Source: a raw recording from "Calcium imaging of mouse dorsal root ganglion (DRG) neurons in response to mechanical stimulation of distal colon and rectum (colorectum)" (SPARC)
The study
Calcium imaging of dorsal root ganglia (DRG) in an ex vivo mouse preparation with the colorectum still attached, to characterise mechanical and chemical sensitivity of colorectal sensory neurons and locate them in thoracolumbar and lumbosacral ganglia.

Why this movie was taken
One of many recordings made across ganglia and stimuli, not selected for its content. It shows the S1 DRG of a male mouse, 26.4 weeks, zymosan group. VGLUT2 sensory neurons express GCaMP6f (brighter when calcium rises); widefield. The stimulus, read from the file name, is mucosal shear (fluid flow along the colorectal lining); onset times are not recorded. Only a small share of a ganglion's neurons serve the colon. Top: fluorescence as deposited, reduced in size. Bottom: same field, aligned, each spot's rise over its baseline relative to its surroundings (black none, white 5%), lightly smoothed in space and time, one contrast throughout. It hides field-wide changes; focus shifts, movement or debris can light it up, and rings or crescents during shifts are probably dust. 175 frames, about 0 to 35 s (estimated from this mouse's other recordings); one frame in 12 kept, so brief events can be missed. Scale not recorded.

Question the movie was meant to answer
Do any S1 neurons change their calcium signal during the recording with mucosal shear, and if so which, when and for how long?

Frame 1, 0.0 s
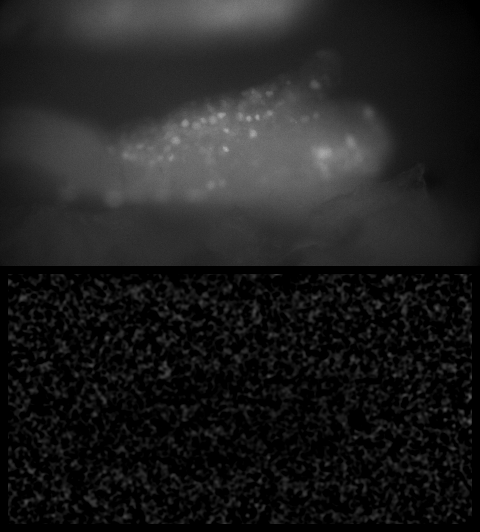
The S1 dorsal root ganglion holds the cell bodies of sensory neurons, each with one axon branch toward the periphery and another toward the spinal cord. A minority innervate the colorectum, which is still attached here. When flow shears the mucosa, force on sensitive endings is expected to open mechanically gated channels. If the depolarisation triggers spikes that reach the ganglion, voltage-gated calcium channels open in the soma and GCaMP6f brightens, typically within a fraction of a second, then fades over a second or more as calcium is cleared. Zymosan, a yeast cell-wall preparation used to provoke colonic hypersensitivity, might enlarge this response, but one recording cannot test that.

The ganglion now appears to be at rest. Dozens of round somata crowd its upper margin, with a brighter cluster near one end, but their steady brightness could reflect strong GCaMP6f expression, higher resting calcium or autofluorescence, so it is not evidence of firing. Deeper cells blur into widefield haze. The rise-over-baseline map shows only fine speckle across tissue and background alike, with no soma-sized spot standing out. One small patch by the bright cluster is darker than the speckle around it, so it may lie below its own baseline; whether a neuron there later rises is worth watching.

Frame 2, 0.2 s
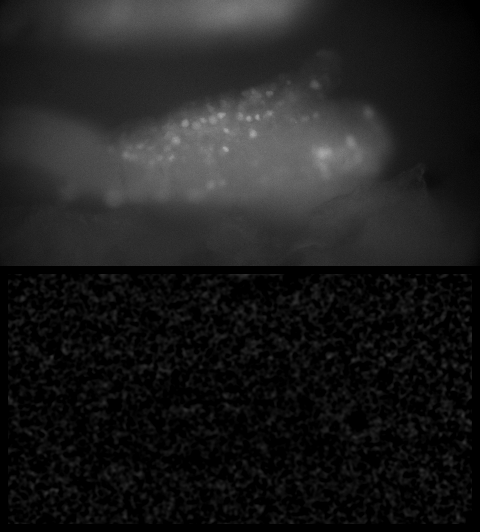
The ganglion's neurons stay quiet over this fifth of a second. The crowded somata along the upper margin and the bright cluster keep their brightness, and no soma-sized spot rises above the speckle. GCaMP6f would usually begin to brighten within this time if a burst of spikes invaded a soma, so there is no sign yet of a shear-evoked volley. It cannot be said whether flow has started, and single spikes could be too small to see.

The one feature that persists is the dark patch beside the bright cluster, which keeps its place and roughly its size while the speckle around it reshuffles. That makes chance noise unlikely. The tissue there is probably dimmer, relative to its surroundings, than its own baseline, as would happen if a neuron there is more active later in the recording. A slight difference in focus or position at the start could do the same, so it is not evidence of inhibition.

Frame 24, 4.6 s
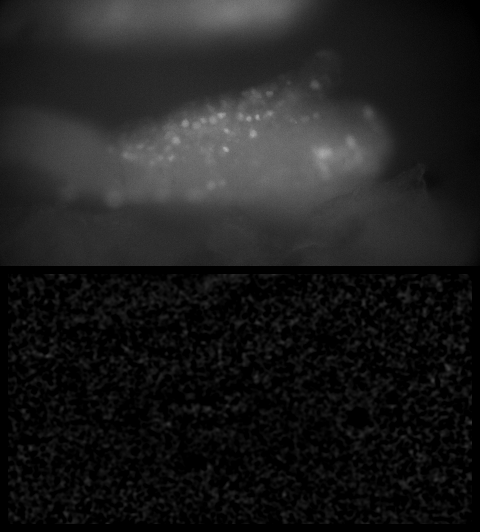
The ganglion's neurons remain quiet through the first 4.6 s, with no soma-sized spot rising above the speckle. GCaMP6f usually fades over a second or more after a strong burst, so a large response would probably have left a trace in the frames kept, though a brief or weak one could be missed. If shear has begun, it has not visibly recruited S1 somata. The silence could equally mean that flow has not started, or that any responding colonic neurons lie too deep in the haze.

The dark patch lies within the bright cluster, over or beside its outer somata. It fades and sharpens irregularly but never turns into a rise, so this is not an event. Its faint rim is expected when each point is compared with its surroundings, and does not show neighbouring cells becoming active. Its persistence for over four seconds still fits a neuron whose baseline is raised by later activity, but slight focus differences remain possible.

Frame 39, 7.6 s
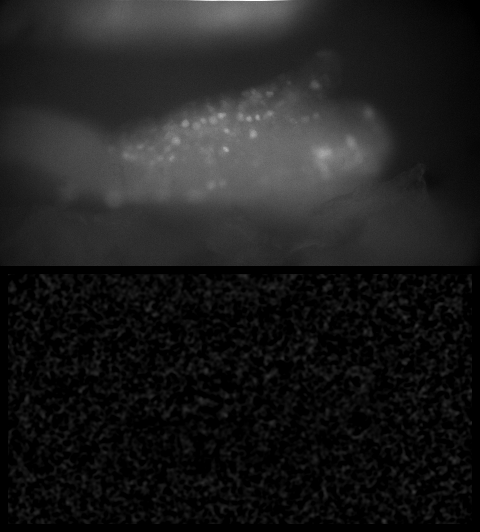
The S1 neurons remain quiet through 7.6 s: no soma-sized spot climbs above the speckle, and the fluorescence of the crowded somata and the bright cluster holds steady. What changes is mechanical. From about 5.4 s the ganglion and the blurred structure beyond it begin to shake, by much less than a soma's width, and from 6.6 s they keep trembling. This could be the flow starting to tug on the attached tissue, but nothing in the movie reports the flow directly. A small speck over the crowded somata near 6.0 s is gone by 6.6 s; it comes with this shaking and leaves no decaying tail, so movement explains it better than a spike. Sustained firing would probably build up calcium over several frames, so any shear applied so far has not driven detectable sustained firing, though weak or sparse spiking remains possible.

The dark patch in the bright cluster is still there, its edge broken by speckle, so the tissue beneath it has not yet risen to its own baseline.

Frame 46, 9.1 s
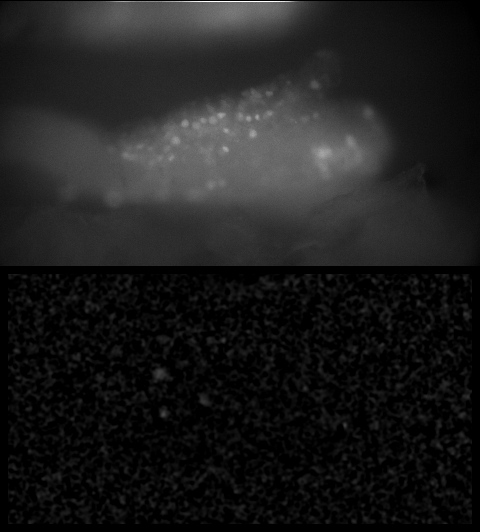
A few places in the ganglion may now be starting the first calcium rises of the recording, although slight tissue movement remains a strong rival explanation. Three compact patches emerge from the speckle near the upper margin at about 8.6 s, are clear by 8.9 s and persist at 9.1 s, when the one nearest the middle of the ganglion is already weaker. Two lie among the crowded somata, where spikes arriving from the periphery could open somatic calcium channels together, as at the start of a shared stimulus such as shear. The third, the largest, appears at or just beyond the tissue edge, where a neuron is less likely.

A smaller speck brightens beside the dark patch in the bright cluster over the same frames. The dark patch briefly blurs at 8.4 s, and the frame's upper edge looks slightly shifted at 9.1 s, so a small displacement could light several spots at once. A smooth decay over seconds in the two patches among the somata would favour calcium.

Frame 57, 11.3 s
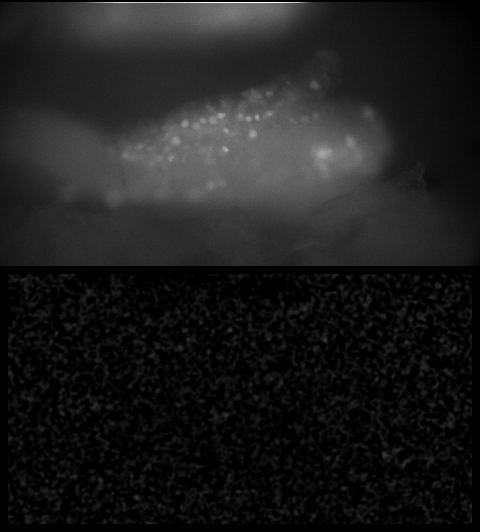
The possible calcium rises have faded, and the ganglion is back to speckle by about 10.7 s. The patch nearest the middle of the ganglion is nearly lost by 9.5 s, its neighbour among the somata is barely traceable at 9.9 s, and the largest, at the tissue edge, lingers faintly to 10.3 s. A staggered fade over one to two seconds would suit somata clearing calcium after short bursts. However, the patches began together while the tissue was trembling, and the longest-lasting one is the least clearly over a neuron, so local shifts at bright edges remain a strong explanation. The two among the somata are doubtful candidates, and none can be tied to shear.

In the bright cluster, the dark patch fills in because the tissue there is gaining fluorescence: it is up about 1% on its level in the first seconds, a gain that began at about 8 to 9 s, while the neighbouring bright cells stay level. This is probably a neuron slowly starting to load calcium, still too weak to stand out as a spot. The speck beside it is gone by 9.9 s.

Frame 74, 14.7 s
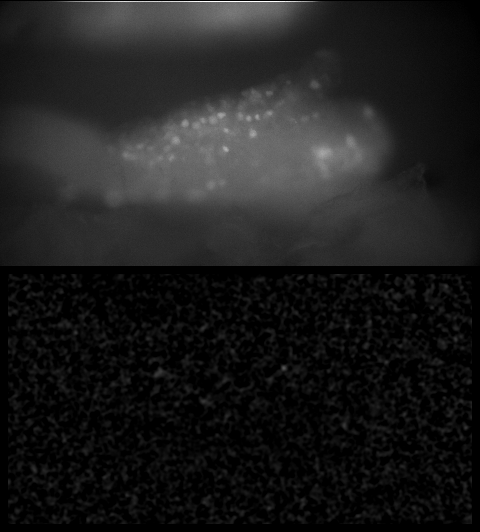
One neuron among the crowded somata, toward the bright-cluster end of the upper margin, has probably begun to raise its calcium. Its spot is absent at 13.3 s, faint at 13.7 to 14.3 s, and clear by 14.7 s, when its fluorescence is about 2% above baseline. A rise that builds over a second suits a soma receiving repeated spikes better than one brief burst.

In the bright cluster, the tissue under the former dark patch stays about 1.5% above its early level, showing only as a faint, flickering smear near 12 s, so a second neuron there may be loading very slowly. Other spots are brief. A patch at the mid-ganglion site of the 9 s episode flashes at 13.1 s, and another at its tissue-edge site at 14.7 s. Recurrence at the same margins while the tissue trembles favours small movements of bright edges over firing, and makes the 9 s patches less convincing as responses.

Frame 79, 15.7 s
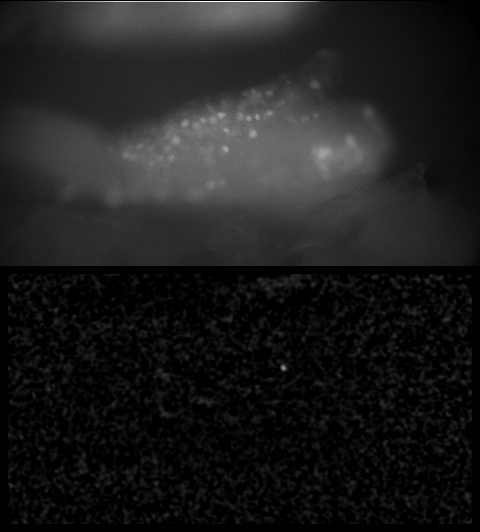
The neuron among the crowded somata, toward the bright-cluster end of the upper margin, keeps raising its calcium and is the strongest candidate response so far. Its spot stays fixed and brightens in uneven steps to its highest level yet at 15.7 s, about two seconds after onset, while the broader edge spot is already lost in speckle by 14.9 s. A single brief burst would usually peak sooner, so this climb suggests repeated spikes, each letting in calcium through somatic channels faster than pumps and buffers remove it. The spot is a little narrower than most in-focus somata nearby, as a small neuron would be; in other mice most colorectal sensory neurons are small or medium-sized [PMC6513768].

The blurred structure beyond the ganglion darkens and then brightens against its baseline, so the tremor continues, but the spot does not follow that reversal. No neighbouring soma joins in, which fits sparse colonic innervation, though with flow onset unknown, spontaneous firing remains possible.

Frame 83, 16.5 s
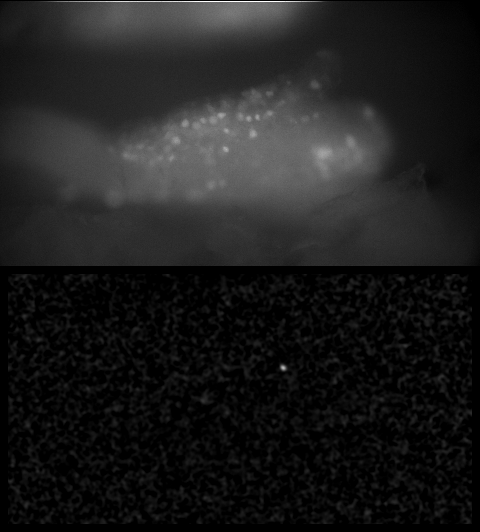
The neuron near the bright-cluster end of the upper margin is still gaining calcium, which strengthens the case for a real response. Its spot stays compact and fixed and brightens by about a quarter from 15.7 to 16.5 s, when its fluorescence is nearly 4% above baseline. The rise has now lasted about 2.8 s. A soma emptying after one brief burst would probably be dimming by now, so continued spiking probably supplies calcium faster than pumps and buffers remove it. The blurred structure beyond the ganglion falls back toward the speckle while the spot grows, further weakening drift as the cause.

A much fainter, streaky patch recurs nearer the middle of the ganglion, clearest from 16.1 s. It lies at the same place as a patch in the 9 s episode, follows the edge of bright somata and comes and goes while the tissue trembles, so small movements explain it better than a weakly loading neuron. So only one neuron is convincingly active; slowly adapting firing to shear would fit, but so would spontaneous discharge.

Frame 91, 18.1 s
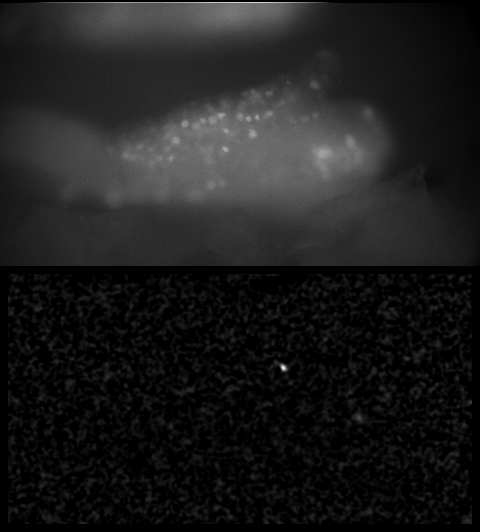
The active neuron near the bright-cluster end of the upper margin is still gaining calcium, about 4.4 s after its rise began. Its spot stays fixed and brightens by more than a third between 16.5 and 18.1 s. Continued spiking probably still brings calcium in faster than the soma clears it. In other recordings, single spikes give separate GCaMP6f transients only at low rates and fuse above about 4 per second [PMC6513768], so a smooth climb like this one would fit brisk firing, though the few frames kept could also hide single spikes.

The second candidate, among the outer somata of the bright cluster, is becoming visible. A faint patch appears there at about 17.3 s, stays in place and is clearest at 18.1 s, still far weaker than the first. It lies at the early dark patch, where fluorescence has been creeping up for several seconds, as expected of a slowly loading neuron. The image shifts slightly at 18.1 s, which could exaggerate it, but neighbouring bright cells have not brightened. The streaky mid-ganglion patch is lost by 17.1 s. Staggered starts could reflect different thresholds to shear, or unrelated firing.

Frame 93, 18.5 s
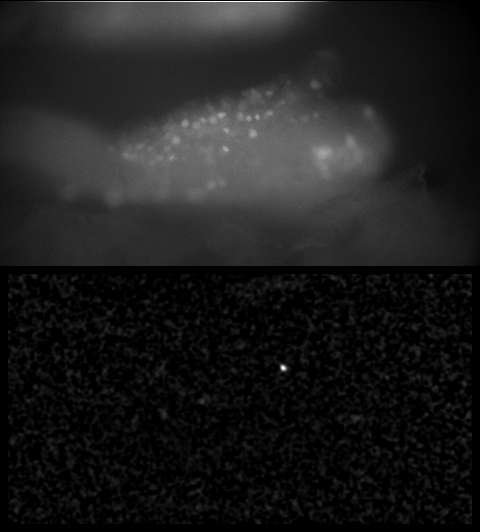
The neuron near the bright-cluster end of the upper margin keeps its calcium high, now about 4.8 s after its rise began. Its spot stays compact and fixed and brightens only slightly from 18.1 to 18.5 s, so calcium entry during continued spiking is probably coming close to balancing removal by pumps and buffers.

The second candidate, in the bright cluster, looks weaker: its patch is dimmer by 18.3 s and a faint smear by 18.5 s. A dip this quick is within the flicker of so faint a signal while the tissue trembles, and fluorescence there remains about 2% above its early level while neighbouring bright cells hold steady. The cell has therefore probably not cleared its load.

Two very faint patches appear at 18.5 s among and just below the somata toward the opposite end, as the blurred structure beyond the ganglion also brightens slightly. That coincidence favours movement or focus over new recruitment. One neuron remains clearly active, its link to shear still untested.

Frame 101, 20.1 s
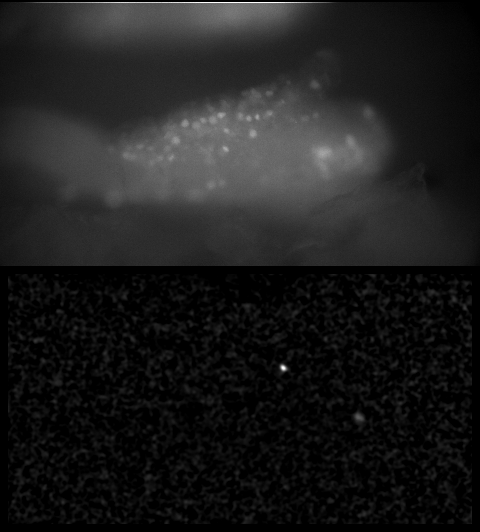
A second neuron, among the outer somata of the bright cluster, is now clearly raising its calcium. Its smear persists at 18.7 s, gathers into a compact patch by 19.1 s and strengthens unevenly to 20.1 s while staying in place, its fluorescence about 3% above the level of the first seconds. Repeated spikes could load the soma this gradually. Its softer, broader outline than the first neuron's would fit a cell lying deeper or out of focus. The bright cells beside it do not brighten with it, and the blurred structure beyond the ganglion no longer stands out, so the rise does not simply follow drift. The faint patches toward the opposite end have faded.

The first neuron holds its calcium high about 6.4 s after onset, probably through continued firing. It is approaching a plateau near 6% above baseline, with its core at the top of the display range. Two sustained rises starting seconds apart would fit afferents with different shear thresholds, or independent spontaneous firing.

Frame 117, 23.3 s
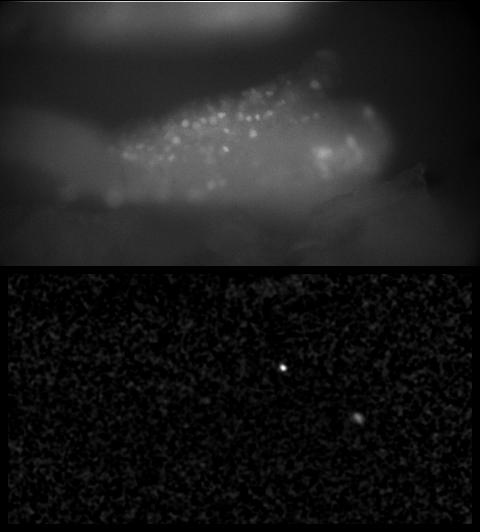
Two S1 neurons now hold raised calcium together, and the second is still gaining. The soma among the crowded cells near the bright-cluster end stays compact and on a plateau about 6% above baseline, some 9.6 s after onset. A single burst would probably have decayed by now, so ongoing spiking probably keeps resupplying calcium at about the rate it is cleared.

The second neuron, in the outer bright cluster, goes on climbing slowly, from about 3 to 4% above its early level, and its spot becomes more compact by 22.3 to 23.3 s. It is stronger by 22.3 s, before the blurred structure beyond the ganglion brightens at 23.3 s, so it does not simply track that movement. Gradual focus drift on bright, out-of-focus cells is also unlikely, since the bright cells next to it stay level. Slow spike-driven loading fits, though so smooth a climb would also be expected if the soma were losing its grip on resting calcium.

No other soma joins, so any shear response here is sparse and sustained.

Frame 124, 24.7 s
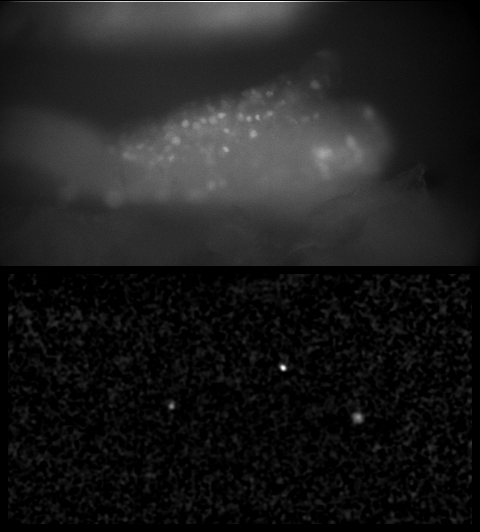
A third neuron, among the crowded somata toward the end of the upper margin opposite the bright cluster, has probably just begun to raise its calcium. Its compact spot is at most a trace at 24.1 s, present at 24.3 s and still in place at 24.7 s, beside a brighter soma that does not change. An onset this quick, over about 0.2 s, fits a burst of spikes opening somatic calcium channels, and is faster than the gradual loading of the other two. The blurred structure beyond the ganglion flickers without the spot following it, which weakens movement as the cause. A fade over the next second or two would suggest one burst; persistence would suggest ongoing firing.

The second neuron, in the outer bright cluster, becomes rounder and slightly brighter, more like a soma loading with calcium. The first holds its high level 11 s after onset. If all three serve the colon, their staggered starts could reflect different shear thresholds, but independent spontaneous firing remains possible.

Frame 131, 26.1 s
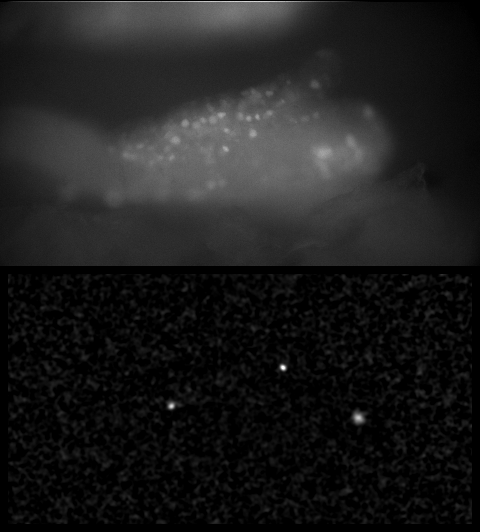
The third neuron, toward the end opposite the bright cluster, sustains its calcium rise and is probably firing repeatedly. Its spot brightens by 24.9 to 25.1 s, about 4% above baseline, dims somewhat through 25.3 to 25.7 s, then recovers by 25.9 to 26.1 s, still in place about 1.8 s after onset. That argues against the single burst considered at 24.7 s. Partial clearance followed by a second burst would produce this dip and recovery, and the dip goes deeper than the usual flicker of the signal.

The second neuron, in the outer bright cluster, keeps loading, its core now clearly brighter than at 24.7 s. The blurred structure beyond the ganglion brightens from 25.3 to 25.9 s and subsides by 26.1 s without the second neuron following it, which favours calcium over movement. The first is still high 12.4 s after onset but no longer gaining; it sags slightly around 25 s and partly recovers. Three distant somata raised together could share a sustained input such as shear, but without a flow onset time this is only a guess.

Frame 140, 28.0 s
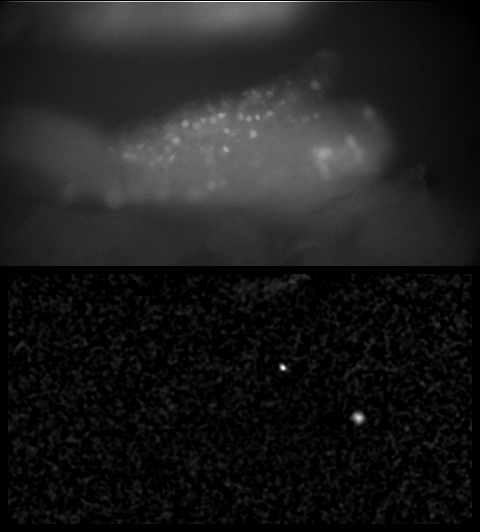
The third neuron, toward the end opposite the bright cluster, has stopped firing or nearly so and is clearing its calcium. Its spot dims from 26.1 s through 26.6 and 26.8 s, is a faint smear at 27.0 s and is lost in speckle by about 27.6 s, so pumps and buffers removed most of the load in roughly a second once entry fell, as usual for GCaMP6f in these somata [PMC6513768]. Its whole response lasted about 3 s, making it a short train or a pair of bursts rather than ongoing firing. In another recording of this ganglion, during distension, the same neuron gives a similar two-peaked burst more than a second before the tissue first visibly moves, so it may fire on its own.

The tremor that began near 6 s stops at about 27.8 s, after this cell has faded. If the tremor marked the flow, the flow has now ended.

The first neuron has lost a little of its peak but remains high 14.3 s after onset; it is probably resupplied by continued spiking, unless it clears far more slowly than the third. The second, in the outer bright cluster, gains slightly.

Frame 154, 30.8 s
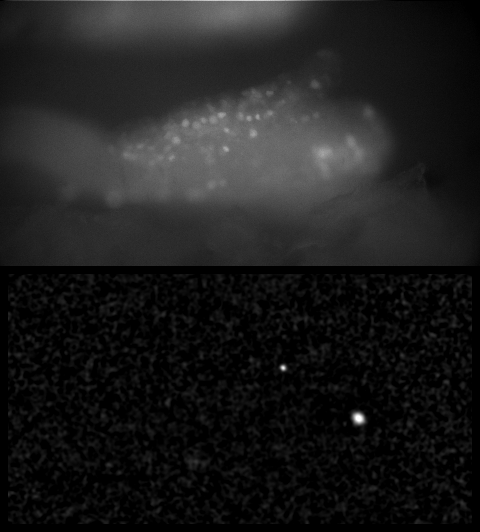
The second neuron, in the outer bright cluster, is loading calcium faster, possibly because its firing rate has increased. Its spot changes little from 28.0 to 29.0 s, then climbs from 29.4 s until its core reaches the top of the display range by 30.4 to 30.8 s. Its fluorescence gains about 1% per second, against roughly a quarter of that earlier, while the bright cells beside it stay level, so this is a convincing calcium rise. It begins after the tremor of the tissue has stopped. If the tremor marked the flow, this acceleration is not driven by ongoing shear; a sensitised afterdischarge, spontaneous firing or failing calcium control would all fit.

The first neuron remains raised about 17 s after onset, but its spot is slightly smaller and dimmer, continuing a slow decline, so its firing may be slowing, as in slow adaptation. Opposite trends in the two cells argue against one shared displacement. The third stays silent.

A faint, broad patch lies over blurred somata near the lower margin, where fluorescence has crept up by little more than 1% over many seconds. It could be a weakly loading, out-of-focus neuron, but it barely exceeds the speckle.

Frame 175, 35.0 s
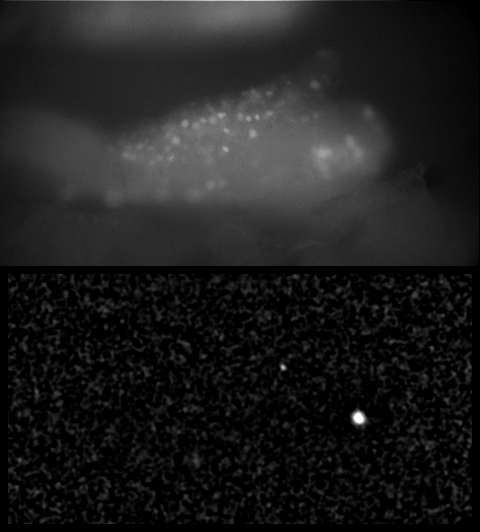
The two sustained neurons now diverge. The first, among the crowded somata near the bright-cluster end, loses calcium gradually from 30.8 s, down by a third or more from its peak, but is still raised at 35.0 s, about 21 s after onset. The third neuron cleared in roughly a second, so this slow decline suggests firing that is slowing rather than stopped, as in slow adaptation. Mitochondria slowly releasing stored calcium after a long load could also prolong it.

The second neuron, in the outer bright cluster, keeps gaining. Its displayed core saturates and only seems to level off; its fluorescence goes on climbing, from about 9 to 12% above its early level, so calcium entry still outpaces removal. The third stays silent. The faint lower-margin patch persists irregularly without becoming a soma.

Over the recording, then, one neuron rises from about 13.7 s and another, very slowly, from about 8 to 9 s, both still raised at the end, and a third is active from 24.3 to about 27.5 s. The tissue's tremor from about 6 to 28 s may mark the flow, but without a recorded onset, shear-evoked and spontaneous firing cannot be separated.

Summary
Colorectal sensory neurons convert force on their endings into spikes. When spikes reach the soma in the ganglion, voltage-gated channels admit calcium and GCaMP6f brightens; pumps and buffers then clear it. The S1 somata were quiet at first. From about 6 to 28 s the tissue trembled, and faint patches at 8.6 to 10.3 s, one at the tissue edge, were probably movement. In the outer bright cluster a neuron began gaining fluorescence very slowly at about 8 to 9 s, stood out by 19 s, steepened after 29.4 s and was about 12% above its early level at the end, still climbing. A neuron among the crowded somata near that end rose from about 13.7 s, reached a plateau near 6% by 20 s and declined slowly from about 24 s. A third, toward the opposite end, was active from 24.3 s, dipped, recovered and was lost by 27.6 s. The long elevations probably reflect continued spiking, the short one a brief train. Most visible somata showed no detectable change.

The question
Partly. Three neurons probably changed their calcium signal. The first, near the bright-cluster end, rose from about 13.7 s to the end (over 20 s), clear at 18.1 and 24.7 s and weaker at 35.0 s. The second, in the outer bright cluster, rose from about 8 to 9 s to the end (about 26 s), faint until 19 s, modest at 24.7 s and strong at 35.0 s. The third lasted about 3 s, seen at 24.7 s. The 9.1 s patches remain unproven. The movie cannot show that shear caused any of this. Flow onset is unrecorded; the tremor may mark it, since other shear recordings of this mouse's S1 and L6 ganglia shake over a similar period. If so, the first two rises and the third's burst fall within the flow, but the second also accelerates after it. The third fires a similar burst in a distension recording before the tissue moves, which points to spontaneous firing. Deep or weakly firing neurons could be missed.

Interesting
1. The two sustained neurons diverge: one declines from about 24 s while the other climbs, fastest after the tremor stops. They could be a slowly adapting afferent and one that is sensitised, firing spontaneously or losing calcium control. I am confident of the divergence, since bright cells beside the climbing one stay level, but not of the cause. Repeated shear steps with timed onset and single-fibre recording would test it.

2. The third neuron dips and recovers, then clears in roughly a second, whereas the first declines over many seconds. GCaMP6f in these somata usually returns to baseline within 1 to 2 s of a spike [PMC6513768], so the first may still be firing, or may clear calcium slowly, for example through mitochondrial release. Confidence is moderate for the kinetics and low for the mechanism. Evoking known spike trains in each cell, with and without blocking mitochondrial calcium exchange, would separate these.

3. Three active somata in one S1 ganglion is a lot for shear alone: in earlier work S1 held 8.3% of 791 colorectal afferents recorded from 14 mice, and about a fifth of those were mucosal, the only shear-responsive class found there, or roughly one per mouse [PMC6513768]. Colonic inflammation in mice raises spontaneous firing of S1 neurons and gap-junction coupling of their satellite glia [PMC4602093], so some activity here may be spontaneous; the active somata lie far apart and no visible neighbour joins them, so coupled firing is not seen. Confidence is low from one ganglion. Recordings without flow, gap-junction blockers and comparison with untreated mice would test it.

